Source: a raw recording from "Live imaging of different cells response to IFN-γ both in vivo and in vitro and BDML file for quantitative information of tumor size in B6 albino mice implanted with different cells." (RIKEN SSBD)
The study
Mouse tumour lines carry an interferon sensing probe and are imaged in culture and in mice. Here, BrafV600E melanoma cells express mCherry-Akaluc luciferase from IFN-gamma-responsive GAS elements. Knockouts (Gnaq, Gq alpha subunit; Ifngr1, IFN-gamma receptor) are in the implanted cells, not the hosts.

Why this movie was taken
It is one session from cohorts imaged on successive days to follow reporter light in tumours of different genotypes; sessions of one cohort are not independent. Anaesthetised B6 albino mice lie in two rows, 4 days after subcutaneous implantation. File note: upper row parental (left) and Gnaq-/- (right); lower row Ifngr1-/- (left) and double knockout (right); sides are inferred, probably three positions each. No IFN-gamma treatment is stated. Left panel: lit reference image, where strong luminescence can show. Right: luminescence, black-red-yellow-white, square-root scale, baseline-subtracted, lightly smoothed, fixed contrast not comparable between movies. 110 frames, 30 s apart, 0 to 54.4 min; frames 13-21 are black (pause, 5.5 to 10.4 min). AkaLumine-HCl was injected intraperitoneally, probably in the pause; exact times unknown. Changes within the session mainly reflect substrate supply; brightness also depends on tumour size and depth. Nominally 500 µm per pixel (unverified).

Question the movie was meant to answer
Where and when is luminescence detected, how does it change over the session, and does it differ between positions?

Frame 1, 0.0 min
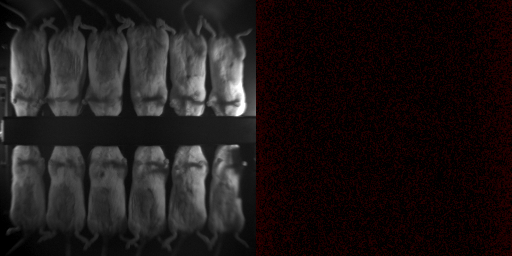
Twelve anaesthetised mice lie in two rows with their heads toward the central bar, each expected to carry a small, four-day-old subcutaneous melanoma. In the parental tumour cells, IFN-gamma binding to a receptor containing Ifngr1 should activate JAK1/2 and phosphorylate STAT1, whose dimers bind the GAS elements and drive mCherry-Akaluc. The hosts' receptors and immune cells are not knocked out, so the IFN-gamma would come from the host, at this early stage probably from NK cells and some T cells. Ifngr1-/- tumour cells should be deaf to it, making their row a control for receptor-independent expression. Losing Gnaq tests whether Gq signalling in the tumour cell alters reporter output.

Light also requires AkaLumine, which Akaluc oxidises using ATP and oxygen, emitting far-red to near-infrared photons that cross tissue well. After intraperitoneal injection, the substrate must be absorbed and carried by blood to each tumour, so the rise will mostly report delivery to enzyme already made.

At present no tumour gives detectable light: the luminescence panel holds only scattered noise, with no focus matching any animal. This fits substrate not yet having been given, so the darkness says nothing about whether IFN-gamma has switched the reporter on, or in which genotype.

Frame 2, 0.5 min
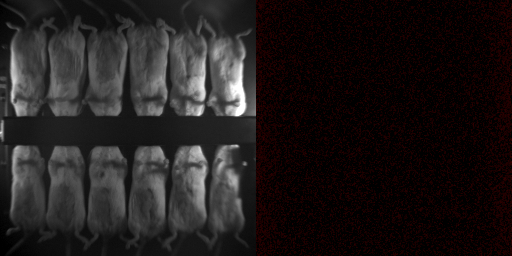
The tumours remain dark 30 s later, and none has begun to emit detectable light. The faint speckle in the luminescence panel is slightly weaker, but it fades across the whole field, including between the animals, so it is detector background rather than a change in any tumour. The mice hold the same posture, as expected under anaesthesia, so any later focus can be matched to an individual animal.

Half a minute is also too short for IFN-gamma signalling to show here: STAT1 can reach the nucleus within minutes, but transcribing, translating and accumulating new mCherry-Akaluc generally takes hours. Whatever enzyme each tumour holds is therefore effectively fixed for now, and is probably idle for lack of AkaLumine. These frames serve as a baseline, with no measurable glow from skin, fur or gut that could later be mistaken for reporter activity, and no difference yet between genotypes.

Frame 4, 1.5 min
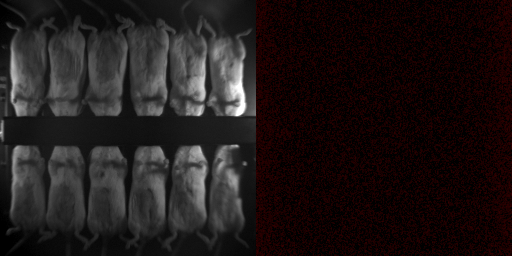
The tumours still give no detectable light in any genotype, so the system has not visibly changed over this minute. The luminescence speckle is somewhat denser again, but it rises over bodies and empty spaces alike and forms no focus over any flank. The slight weakening noted at 0.5 min was therefore flicker in the detector background, not the start of a trend.

The steady darkness across all twelve mice is most simply explained by AkaLumine not yet having reached the tumours, probably because it has not been injected. Parental cells that had already made Akaluc in response to host IFN-gamma would look the same as Ifngr1-/- cells that had made none, so the baseline cannot yet separate the genotypes.

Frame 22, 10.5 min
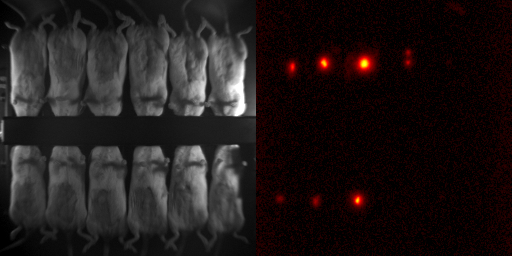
Tumours in seven mice now clearly emit light, so AkaLumine has very probably been injected during the pause and reached Akaluc already present in the melanoma cells. All mice were still dark in the last frame before the pause, at 5.5 min, so the onset fell unseen between then and now. The mice have shifted slightly, as handling for injection would cause. Light comes from compact foci over the hindward half of each trunk, well inside the body outline and not from whole bodies, as expected for enzyme confined to implanted cells.

On the inferred layout, all three parental tumours glow. Of the Gnaq-/- mice, one shows two weak foci and one a barely perceptible spot. All three Ifngr1-/- tumours also glow, two dimly and one strongly, so GAS output does not seem to need the IFN-gamma receptor entirely; basal promoter activity or another STAT-activating cytokine could supply it. No double knockout is clearly visible. The weakness of Gnaq-/- tumours may reflect less reporter, smaller tumours or later injection, which later frames may help separate.

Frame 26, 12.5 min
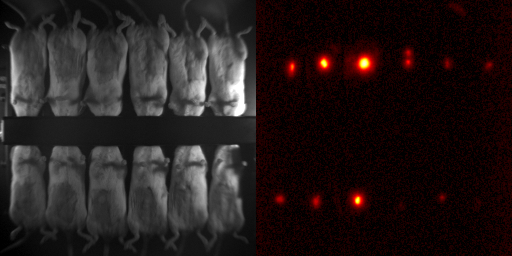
AkaLumine is now reaching the late-starting tumours, and all three Gnaq-/- mice emit. The second, barely perceptible at 10.5 min, strengthens from 11.0 min, and the third is clear by 11.5 min. Among the double knockouts, the middle tumour becomes a clear small focus, the first is only just above background, and the third is at most a trace. Substrate is also still pouring into the early starters: the two brightest parental tumours and the bright Ifngr1-/- tumour nearly double in two minutes, and the two dim Ifngr1-/- tumours at least double.

Two minutes is too short for new Akaluc to explain this, so the cells are probably using enzyme made earlier as substrate arrives. The later onset toward one end of each row fits injections given mouse by mouse, though low enzyme content would also delay crossing the detection threshold. The near-absence of double-knockout light at 10.5 min was therefore not proof of a silent reporter. Parental tumours still outshine Gnaq-/- ones, on average more than tenfold, but supply is rising everywhere, so this ranking is provisional.

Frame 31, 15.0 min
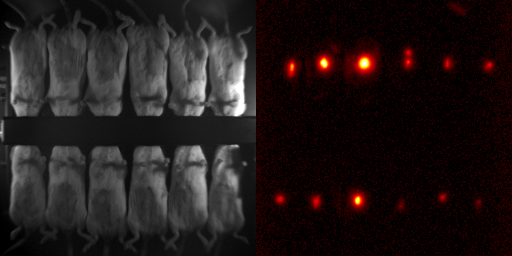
Delivery of AkaLumine has now revealed reporter in every tumour: all twelve emit, as the first and third double-knockout tumours build from traces into small, faint foci, clearest by 14.5 to 15.0 min. Even melanoma cells lacking both Gnaq and Ifngr1 therefore appear to hold some Akaluc, which supports GAS-driven expression, basal or from other STAT-activating cytokines, without the tumour cell's IFN-gamma receptor.

The second and third Gnaq-/- tumours nearly triple in 2.5 min and reach about half the output of the first, whose paired foci also brighten by roughly 40%. This convergence suggests their late start was largely slower or later substrate supply rather than much lower enzyme content. The middle double knockout still outshines its neighbours on both sides, however, so injection order alone cannot explain that group; enzyme amount, viable tumour mass, perfusion or depth probably contribute.

The brightest parental tumour and the bright Ifngr1-/- tumour gain only about 15%, perhaps nearing their maximum, while the first two parental tumours still gain a third to a half. Double knockouts remain weakest overall, but the ranking is provisional while nearly all are rising.

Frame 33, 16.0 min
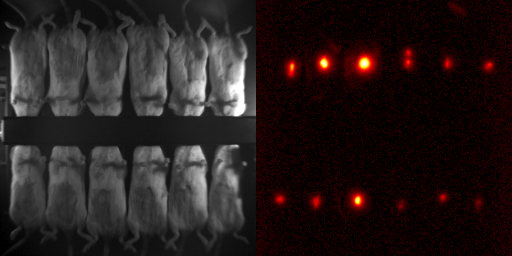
AkaLumine is still filling most tumours over this minute. All twelve emit from the same places, and the slowest gain most: the third Gnaq-/- tumour brightens by about a quarter, the second by a seventh, and the double knockouts by roughly 15 to 40%, though the faintest of these lie close to noise. The first two parental tumours also gain about a tenth. The brightest parental tumour alone is essentially level, so there delivery probably balances consumption and clearance. The square-root scale compresses these changes and makes bright foci look steadier than they are.

The second and third Gnaq-/- tumours are still well below the parental ones but climbing faster, so late substrate arrival could yet explain part of that gap, beside enzyme content, viable mass, perfusion or depth. The weak halo around the brightest parental tumour rises with its core, so it is probably scattered light from one focus, not spreading melanoma cells. A faint streak beyond the hindquarters of the Gnaq-/- mice lies on no animal and appeared when the tumours lit, so it is probably reflected light and should not be counted as tumour signal.

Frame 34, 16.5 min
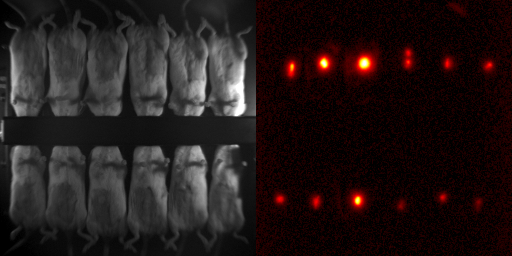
The slow tumours keep filling with AkaLumine even over these 30 s. The second and third Gnaq-/- tumours and all three double knockouts brighten by roughly 12 to 25%, and the first parental by about a tenth, while the two brightest parental tumours and the two brighter Ifngr1-/- tumours change by only 1 to 3%. Single steps in the faintest foci are uncertain, but so many slow tumours rising together continues the gain of the previous minute. The mice have not visibly moved, so posture is not producing it.

In the level tumours, Akaluc is turning over AkaLumine at a nearly constant rate, probably because delivery from the peritoneum and blood roughly matches clearance and consumption; in the others, delivery still exceeds loss. Neither pattern reports IFN-gamma signalling, since promoter activity would alter enzyme content too slowly to register in half a minute. One Ifngr1-/- tumour remains about six times brighter than its two neighbours of the same inferred genotype, so differences between individual tumours are as large as those between groups. Genotype alone therefore cannot explain the brightness.

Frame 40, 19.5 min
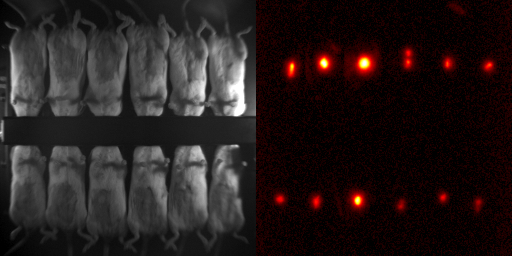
AkaLumine is still accumulating in most tumours, fastest in the slowest: over these three minutes the third double-knockout tumour doubles into a distinct focus, the first gains about three quarters and the middle one about a third. The middle double knockout therefore rises too, but more slowly, so its lead over its neighbours is shrinking. The second and third Gnaq-/- tumours brighten by nearly half, and the first Gnaq-/- and first parental by a quarter. The second parental and the bright Ifngr1-/- tumour gain only 7 to 14%, and the brightest parental tumour is level.

Because the rate of rise falls steadily from late starters to early ones, slower or later substrate supply, perhaps from later injection or poorer perfusion, is more likely than new reporter synthesis. Part of the double knockouts' and Gnaq-/- tumours' earlier deficit thus reflected timing. The double knockouts remain the dimmest group, at about half the output of the dim Ifngr1-/- tumours, so how much lower their enzyme content is, if at all, cannot be judged until they level off.

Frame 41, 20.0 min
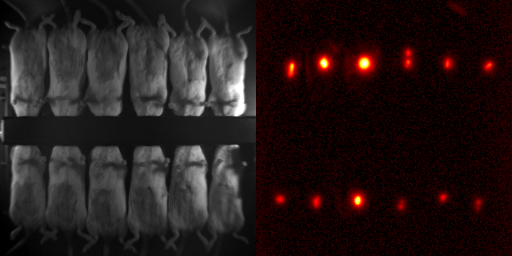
The tumours change little over these 30 s, though the slow ones edge upward: the first double knockout gains roughly 14%, the second Gnaq-/- about 8%, and the third double knockout about 4%, close to the noise of single frames. The two brightest parental tumours stay level. None of the slow tumours dims, so there is no sign that their AkaLumine supply has levelled off. The anaesthetised mice have not visibly moved, so posture is not hiding a change.

The shapes of the foci are stable from one frame to the next, but they reflect supply as well as cell position. The first parental tumour has lengthened toward the head since light was first seen, as that end filled later than the tailward end, so substrate probably reached parts of one tumour at different speeds. The first Gnaq-/- tumour has been paired from the start, and its two foci brighten together. They could be two cell deposits left by implantation or one tumour partly shaded by overlying tissue, and these frames cannot separate the two.

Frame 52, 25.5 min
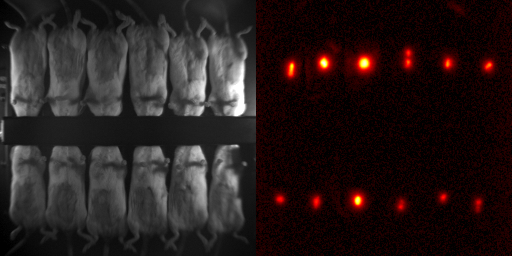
The tumours now divide into those still gaining AkaLumine and those starting to lose it. Over these 5.5 min the first and third double knockouts each brighten by about two thirds, and both resolve into two adjoining lobes. The Gnaq-/- tumours also climb, by about a fifth to a half, and the first parental by about a tenth, mostly by filling its headward end. The middle double knockout gains about a fifth, so the three double knockouts are converging and approach, without yet reaching, the two dim Ifngr1-/- tumours.

Meanwhile the brightest parental tumour loses about a sixth of its light and the second parental about 6%, while the bright Ifngr1-/- tumour holds level. These are the tumours that filled earliest, so substrate loss probably now exceeds delivery in them; local depletion of oxygen or ATP could look the same. New Akaluc synthesis is unlikely to explain the rises on this timescale. Comparing genotypes at a single moment is therefore misleading, since the tumours stand at different points of the same rise and fall. Two parental tumours and one Ifngr1-/- tumour remain brightest.

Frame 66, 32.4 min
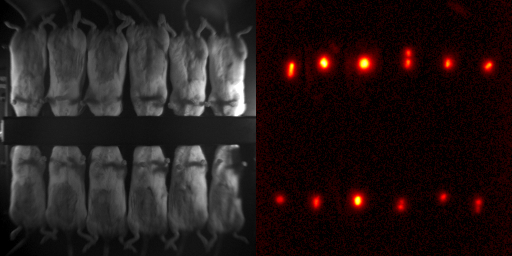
The tumours share no plateau: over these seven minutes early-filling ones fade while late-filling ones still gain AkaLumine. The brightest parental tumour loses about another sixth, the second parental nearly a tenth, and the first Ifngr1-/- tumour dims. The first and third double knockouts rise by about 25 to 30%, the first and third Gnaq-/- by about a fifth to a quarter, and the second Ifngr1-/- also gains. The first parental, bright Ifngr1-/- and middle double-knockout tumours are near level, probably at their maxima. Substrate loss therefore leads in some tumours and delivery in others.

Parental tumours are brightest apart from the third Ifngr1-/- tumour, Gnaq-/- tumours intermediate, and double knockouts dim, though two of them now match or pass the fading first Ifngr1-/- tumour. The parental lead over Gnaq-/- has shrunk from more than tenfold at 12.5 min to about threefold, so timing had exaggerated it. The remaining order would fit host IFN-gamma adding to receptor-independent reporter expression, but that is a guess, with about three mice per group and tumour mass and depth uncorrected. A one-frame speck near 29.9 min is probably a detector hit, not cells.

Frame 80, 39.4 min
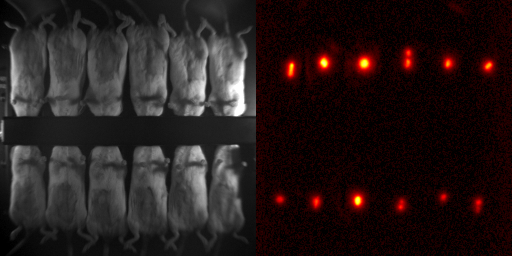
Early-filling tumours go on losing light while the slowest reach their maxima. Over these seven minutes the brightest parental tumour falls by about 15%, the second parental by about a tenth, and the middle double knockout, an early starter in its group, by about a sixth. The first and third double knockouts add only about 5% and are levelling off, while the Gnaq-/- tumours still creep upward by 4 to 10%. The first parental tumour is level overall, but its tailward end fades as its headward end brightens, which fits substrate washing out of one part while still filling a slowly perfused one. Opposite trends in individual mice, and within one tumour, would be hard to explain by a common change in IFN-gamma signalling.

The genotype order is unchanged, and the bright third Ifngr1-/- tumour still stands about four to eight times above its two group mates. Because that gap has outlasted the substrate rise, delayed delivery is an unlikely cause. Persistent differences in enzyme content, viable tumour mass, perfusion or depth are more plausible, and light alone cannot separate them.

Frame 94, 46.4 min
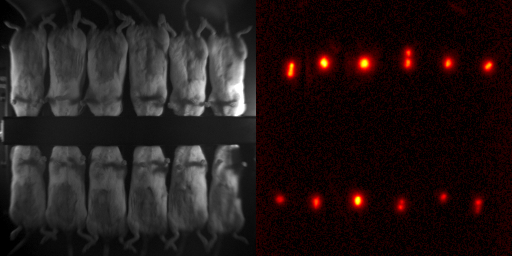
AkaLumine loss now outweighs delivery in about half of the tumours. Over these seven minutes the two brightest parental tumours and the middle double knockout each lose about 13 to 15% of their light, and the bright third Ifngr1-/- tumour, level until recently, loses about a tenth. The first Ifngr1-/- tumour also drifts down. The first Gnaq-/- and second Ifngr1-/- tumours still gain 5 to 8%, and the first parental, the other Gnaq-/- and the first and third double-knockout tumours change little. The fading of the middle double knockout thus continues from the previous interval.

A loss near 2% per minute in tumours of three inferred genotypes points to clearance or consumption of substrate, perhaps with local limits of oxygen or ATP, more than to a genotype-specific change in Akaluc. Gradual enzyme turnover or slow induction by host IFN-gamma could be hidden beneath it. The genotype order is unchanged, but longer observation of the same animals adds no independent mice, so it makes the individual differences more certain without strengthening the case that genotype causes them.

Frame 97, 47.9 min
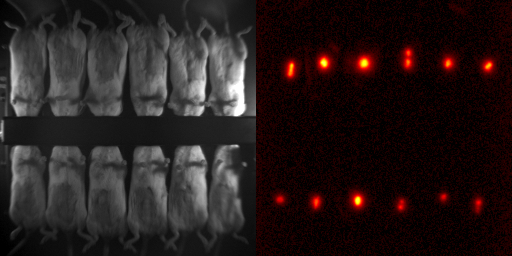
The tumours change little over these 90 s. The two brightest parental tumours lose a further 3 to 4%, in line with their slow fade, while most other foci move by no more than their usual fluctuation. The first parental tumour dips by about a tenth, but its output has swung by a similar amount before, so this is not yet a decline. The mice have not visibly moved, so posture is not hiding a change.

Akaluc needs ATP and oxygen as well as AkaLumine, so continued light from every tumour means that at least some melanoma cells in each remain alive and supplied under prolonged anaesthesia. It does not show that perfusion is healthy, because opposing changes in substrate, oxygen and enzyme could offset one another. A sudden fall in all four genotype groups together would have pointed to failing circulation, and none is seen. The interval is too short to reveal a change in IFN-gamma-driven enzyme synthesis, and it leaves the differences between genotypes as uncertain as before.

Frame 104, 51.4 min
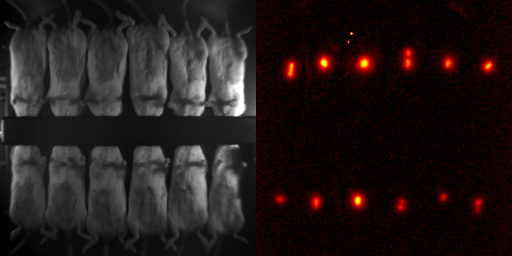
The early-filling tumours keep fading slowly over these 3.5 min: the two brightest parental tumours, the first and third Ifngr1-/- tumours and the middle double knockout each lose about 5 to 8%. The Gnaq-/- tumours, the second Ifngr1-/-, the first parental, and the first and third double knockouts show no clear trend beyond fluctuation. AkaLumine loss therefore still exceeds delivery in the first set and roughly balances it in the second, about 41 min after light was first seen. The persistent differences between tumours gain no new explanation.

Two sharp points appear only at 51.4 min, by the hindquarters of the third parental mouse. They are much smaller than any tumour focus, and both were absent 30 s earlier. Neither migrating melanoma cells nor newly induced Akaluc could become that bright so abruptly, so they are probably detector hits, like the speck near 29.9 min, and not metastases.

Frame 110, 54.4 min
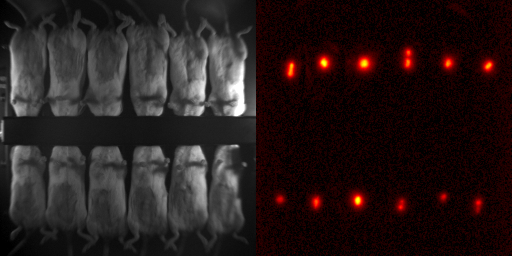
The tumours end the session divided. The early-filling ones have faded, the brightest parental to about 42% of its maximum, the second parental to just over half and the middle double knockout to about 60%, while the Gnaq-/- and second Ifngr1-/- tumours remain near their highest output. Over these last three minutes the changes are only a few percent. The two points by the third parental mouse are gone 30 s later, and another lasts one frame at 52.4 min near the first two parental mice's hind limbs, which supports detector hits over metastases. The faint band along the second parental mouse's side has followed the first parental tumour's brightness, so it is probably that tumour's light caught by the neighbour's fur.

Across the session, light appeared once AkaLumine probably arrived, then rose, peaked and fell at different times in different tumours, so the time course mainly reports substrate supply. On the inferred layout, parental tumours are generally brightest and double knockouts among the dimmest, as expected if host IFN-gamma adds to receptor-independent Akaluc expression. The bright third Ifngr1-/- tumour, and uncorrected tumour mass and depth, leave that and any effect of Gq loss unproven.

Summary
IFN-gamma from the host should act through Ifngr1, JAK1/2 and STAT1 on GAS elements, so that melanoma cells make mCherry-Akaluc. Light then also needs AkaLumine, ATP and oxygen. All tumours were dark from 0 to 5.5 min. After the pause, seven mice had glowing foci over the hindward trunk at 10.5 min, so the substrate had very probably been injected and had reached enzyme already made. Gnaq-/- tumours followed by 12.5 min, and all twelve emitted by 15.0 min.

Each tumour then rose, peaked and fell on its own schedule, with no shared plateau. The brightest parental tumour peaked at about 14 to 20 min and fell to about 42% of its maximum by 54.4 min. The second parental peaked near 19 min and fell to just over half. The first and third Ifngr1-/- and the middle double knockout peaked at about 24 to 28 min and then fell by about a fifth to two fifths. The first and third double knockouts climbed until about 35 to 39 min, and the Gnaq-/- and second Ifngr1-/- tumours were still near their maxima at the end. Early-filling tumours were therefore probably losing substrate while slower ones filled or held. No IFN-gamma response can be read from this time course.

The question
The movie answers where and when clearly, and differences between positions only partly. Light comes from one compact, elongated or paired focus per mouse: absent at 0 min, uneven at 12.5 min, present in all twelve by 15.0 min and still there at 54.4 min. Positions differ in onset, peak time and brightness. On the inferred layout, parental tumours are generally brightest, Gnaq-/- intermediate, and double knockouts dim, overlapping the first Ifngr1-/- tumour after about 30 min. The third Ifngr1-/- tumour breaks the order at every time after onset. The mean parental lead over Gnaq-/- shrinks from about fourteenfold at 12.5 min to about twofold at the end, so each tumour's own maximum is a fairer measure, giving about threefold. In the separate July cohort on day 4, double knockouts are again dimmest, but a Gnaq-/- tumour is brightest. With about three mice per group and no size correction, genotype effects remain unproven.

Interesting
1. Tumours lacking Ifngr1 still glow, one very brightly. Basal promoter activity or type I interferon could drive Akaluc, since STAT1 homodimers bind GAS sites in response to all interferon types (PMC5985295). The light is certain; the cause is not. Test: confirm the knockout, compare with a mutated-GAS reporter, block IFNAR1, and normalise to a constitutive luciferase of different substrate specificity.

2. Parts of one tumour fill at different speeds. The first parental lengthens toward the head until both ends are similarly bright, its tailward end fading as the other rises, and the first and third double knockouts become two-lobed by 25.5 min. Separate deposits or regions with different perfusion could explain this. I am confident of the shapes, less so of the cause. Test: inject a perfusion dye, then section for mCherry and vessels.

3. Kinetics differ between tumours: the third parental fades from about 20 min while the first and third double knockouts are still rising. Injection order may contribute, but the middle double knockout outpaces both its neighbours here and again the next day in the same cohort, which suggests a lasting property of that tumour or mouse, such as perfusion or depth. In other work, Akaluc cells in the lung peaked about 5 min after a more concentrated intraperitoneal dose (PMC8803776), faster than any tumour here seems to. I am confident of the opposing trends. Test: record injection times, and give substrate intravenously or a second dose.

